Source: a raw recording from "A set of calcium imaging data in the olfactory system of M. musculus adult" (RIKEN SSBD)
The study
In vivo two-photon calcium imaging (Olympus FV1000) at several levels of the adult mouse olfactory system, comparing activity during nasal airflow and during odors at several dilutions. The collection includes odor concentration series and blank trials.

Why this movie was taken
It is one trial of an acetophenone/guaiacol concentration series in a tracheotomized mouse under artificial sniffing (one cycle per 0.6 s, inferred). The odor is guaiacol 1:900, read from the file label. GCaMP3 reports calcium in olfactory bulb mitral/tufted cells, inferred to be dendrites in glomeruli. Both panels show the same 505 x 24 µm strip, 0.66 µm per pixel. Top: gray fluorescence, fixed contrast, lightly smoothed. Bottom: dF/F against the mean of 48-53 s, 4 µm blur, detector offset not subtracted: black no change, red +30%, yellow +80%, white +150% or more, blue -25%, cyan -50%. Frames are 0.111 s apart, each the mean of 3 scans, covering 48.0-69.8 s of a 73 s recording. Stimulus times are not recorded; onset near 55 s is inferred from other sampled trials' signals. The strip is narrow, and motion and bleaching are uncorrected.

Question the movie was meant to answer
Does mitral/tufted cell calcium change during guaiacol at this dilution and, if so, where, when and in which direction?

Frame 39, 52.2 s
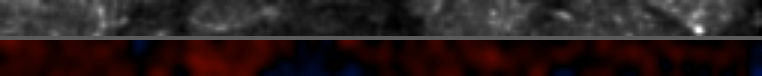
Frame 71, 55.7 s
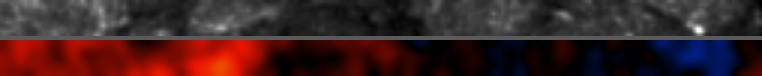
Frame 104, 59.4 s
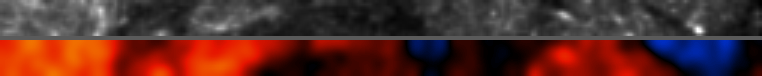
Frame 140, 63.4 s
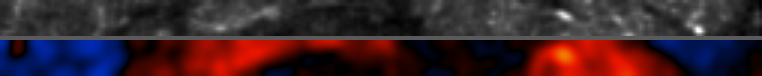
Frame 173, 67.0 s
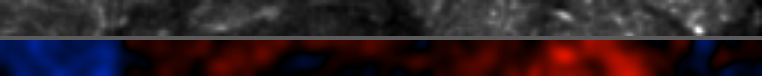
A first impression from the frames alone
Odor splits the sniff cycle into two phase groups, with the end region apart. Seen: at 59.2 s the end region is high while the oval and the late-joining neuropil are low. At 59.4 s those two brighten together, and by 59.7 s both have dropped while the end region remains high. From notes: the oval trails the end region by about 0.16 s during odor, but cycled in step before odor and in the blank, with only 0.04 s left at the end. The late-joining territory seems to share the oval's phase. Inference: the end region may have advanced rather than the oval being delayed, as expected if a strongly driven glomerulus crosses threshold earlier in each sniff. This would be a latency code.

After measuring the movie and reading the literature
Guaiacol splits glomeruli into early and late sniff-phase groups
In one recording, patches of the mouse olfactory bulb that brightened together on every artificial sniff fell out of step during guaiacol, one moving about 70 thousandths of a second earlier and two others about 70-80 thousandths later, a pattern like the known coding of odors by timing within the sniff.

This rests on one guaiacol trial in one mouse. No repeat, other guaiacol dilution, unaveraged scan, sniff trace or recording of inhibition was available, so the first reader's main test could not be run.

In odorless air most of this strip brightens together once per 0.600 s. During guaiacol the end region and the oval fall out of step: the oval trails by more than 100 ms in 9 of 9 odor cycles, 0 of 10 before, 0 of 6 after, and 0 of 25 in the blank. The first reader's ordering at frames 102-107 is right, but the end region dips at frames 105-106 rather than staying high.

Measured against the pre-odor clock, the end moved 72 ms earlier, the oval 71 ms later and the late territory 83 ms later, each in 9 of 9 cycles. The reader guessed that the end advanced rather than the oval being delayed; both happened.

Processing does not explain it. The lag is 154 ms from the color panel and without gamma inversion, and averaging three scans affects all territories alike. Raised fluorescence alone does not shift phase: the blank oval rises 43% and shifts 1 ms. Simulated saturation gives at most 25 ms. A small sniff-locked apparent movement exists in the oval but is no larger during odor.

A latency code is only partly supported. With acetophenone, the late territory and glomC advance in 3 of 3 trials, by more at higher concentration. The late territory therefore changes direction with the odor. But several measurements go against a simple strength rule: mid is not monotonic, the bright territory advances at 1:2700 while suppressed, and end and oval reach similar guaiacol levels yet shift oppositely. The end also rises more slowly, reaching 90% at 58.3 s against 56.2 s. The oval is delayed 17-25 ms in all acetophenone trials, so part of its delay is not specific to guaiacol; and 40 ms of lag remains after guaiacol. glomC drifts 33 ms in the blank, so its guaiacol shift is discounted.

I infer earlier excitation in some glomeruli and inhibition or later input in others; that cause is untested. The nearest opened paper, PMC5684307, describes early units shortening with concentration and late units preceded by inhibition. The probable source, Iwata et al. 2017, names phase coding of odor identity in its title but could not be opened. What may remain new is small: near-equal opposite shifts in one strip, with fast and slow order reversed.

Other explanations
1. Indicator saturation or slow decay, about 0.04. Against: in the blank the oval rises to 1.43 and shifts 1 ms [-10,9]; opposite shifts at similar levels; simulation gives -5 to +25 ms. For: GCaMP3 nonlinearity is only roughly modelled. Linear deconvolution is phase-neutral here and is no evidence.

2. Sniff clock change, under 0.03. Against: simultaneous opposite shifts; end and bright return to within 3 ms of pre-odor phase. The clock is extrapolated, not recorded.

3. Motion or focus, about 0.03. For: the oval crop has a sniff-locked apparent horizontal movement of 0.15 display px (about 0.03 µm if 3x enlargement is divided out), possibly itself caused by the changing signal. Against: it is 0.16 px before odor, so does not grow with the split; end 0.02 to 0.04 px, bright 0.01 to 0.02 px. Focus change along z is not measurable.

4. Neuropil mixing, about 0.05 as the main cause. It can blur borders and mid, not create opposite shifts.

5. Threshold latency with end advance alone, about 0.1. Against: oval delay in 9 of 9 cycles. For: acetophenone trend.

6. Trial fluctuation unrelated to odor, about 0.05. For: 1 guaiacol trial; the blank has large level changes, and glomC drifts +33 ms there. Against: blank end-oval lag exceeds 100 ms in 0 of 25 cycles.

7. Display processing or averaging, about 0.02. Lag is 154 ms from the dF/F colors and 154 ms without gamma inversion. The 3-scan mean is common to all territories, so it blurs waveforms without offsetting one territory from another.

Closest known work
Nearest paper opened: PMC5684307, Primacy code (passages read). Same: early mitral/tufted units get earlier with concentration (mean 15.5 ms per step), late units are preceded by transient inhibition read as increased latency. Differs: spikes in units, not glomerular territories measured against an odorless-air rhythm. Left over here: both directions, similar in size, between nearby territories in one trial.

PMC8059884 (passages read): glutamate onto mitral/tufted dendrites; glomerular onset latencies span 127 ms in awake mice. Same scale; no shift from an air-driven phase in the passages read.

PMC7378796 (passages read): airflow-locked rhythms; cites Iwata 2017 for airflow locking and phase advance with faster airflow.

PMC6597857 (passages read): artificial inhalation calcium imaging, diverse latencies, feedforward inhibition suggested; 0.25 Hz inhalation.

PMC6367436 (passages read): phase-dependent lateral inhibition, optogenetic.

PMC6325545 (passages read): latency with sniff duration. PMC6397952 (passages read) and PMC3610170 (no match): nothing closer found.

Iwata et al. 2017: not opened, no PMC id; by its title the same phenomenon and probably the closest of all.

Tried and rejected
Opening another guaiacol trial (not in the list). Linear deconvolution: phase-neutral by construction. Saturation simulation: too small and wrong for opposite signs. Subtracting 0.5-1x of the pre-odor rhythm keeps the order (end 0.444-0.410 s, oval 0.047-0.084 s) but the fraction is unknown. Claim that phase is fully set in the first cycle: narrowed, since early windows straddle onset and the end's lead grows from 54 to about 70 ms. Phases of suppressed territories with amplitude 0.01-0.03 (end during acetophenone) not interpreted; this explains the scattered end-oval lags there (1, 2 and 0 of 9 cycles above 100 ms). Unaveraged scans unavailable.

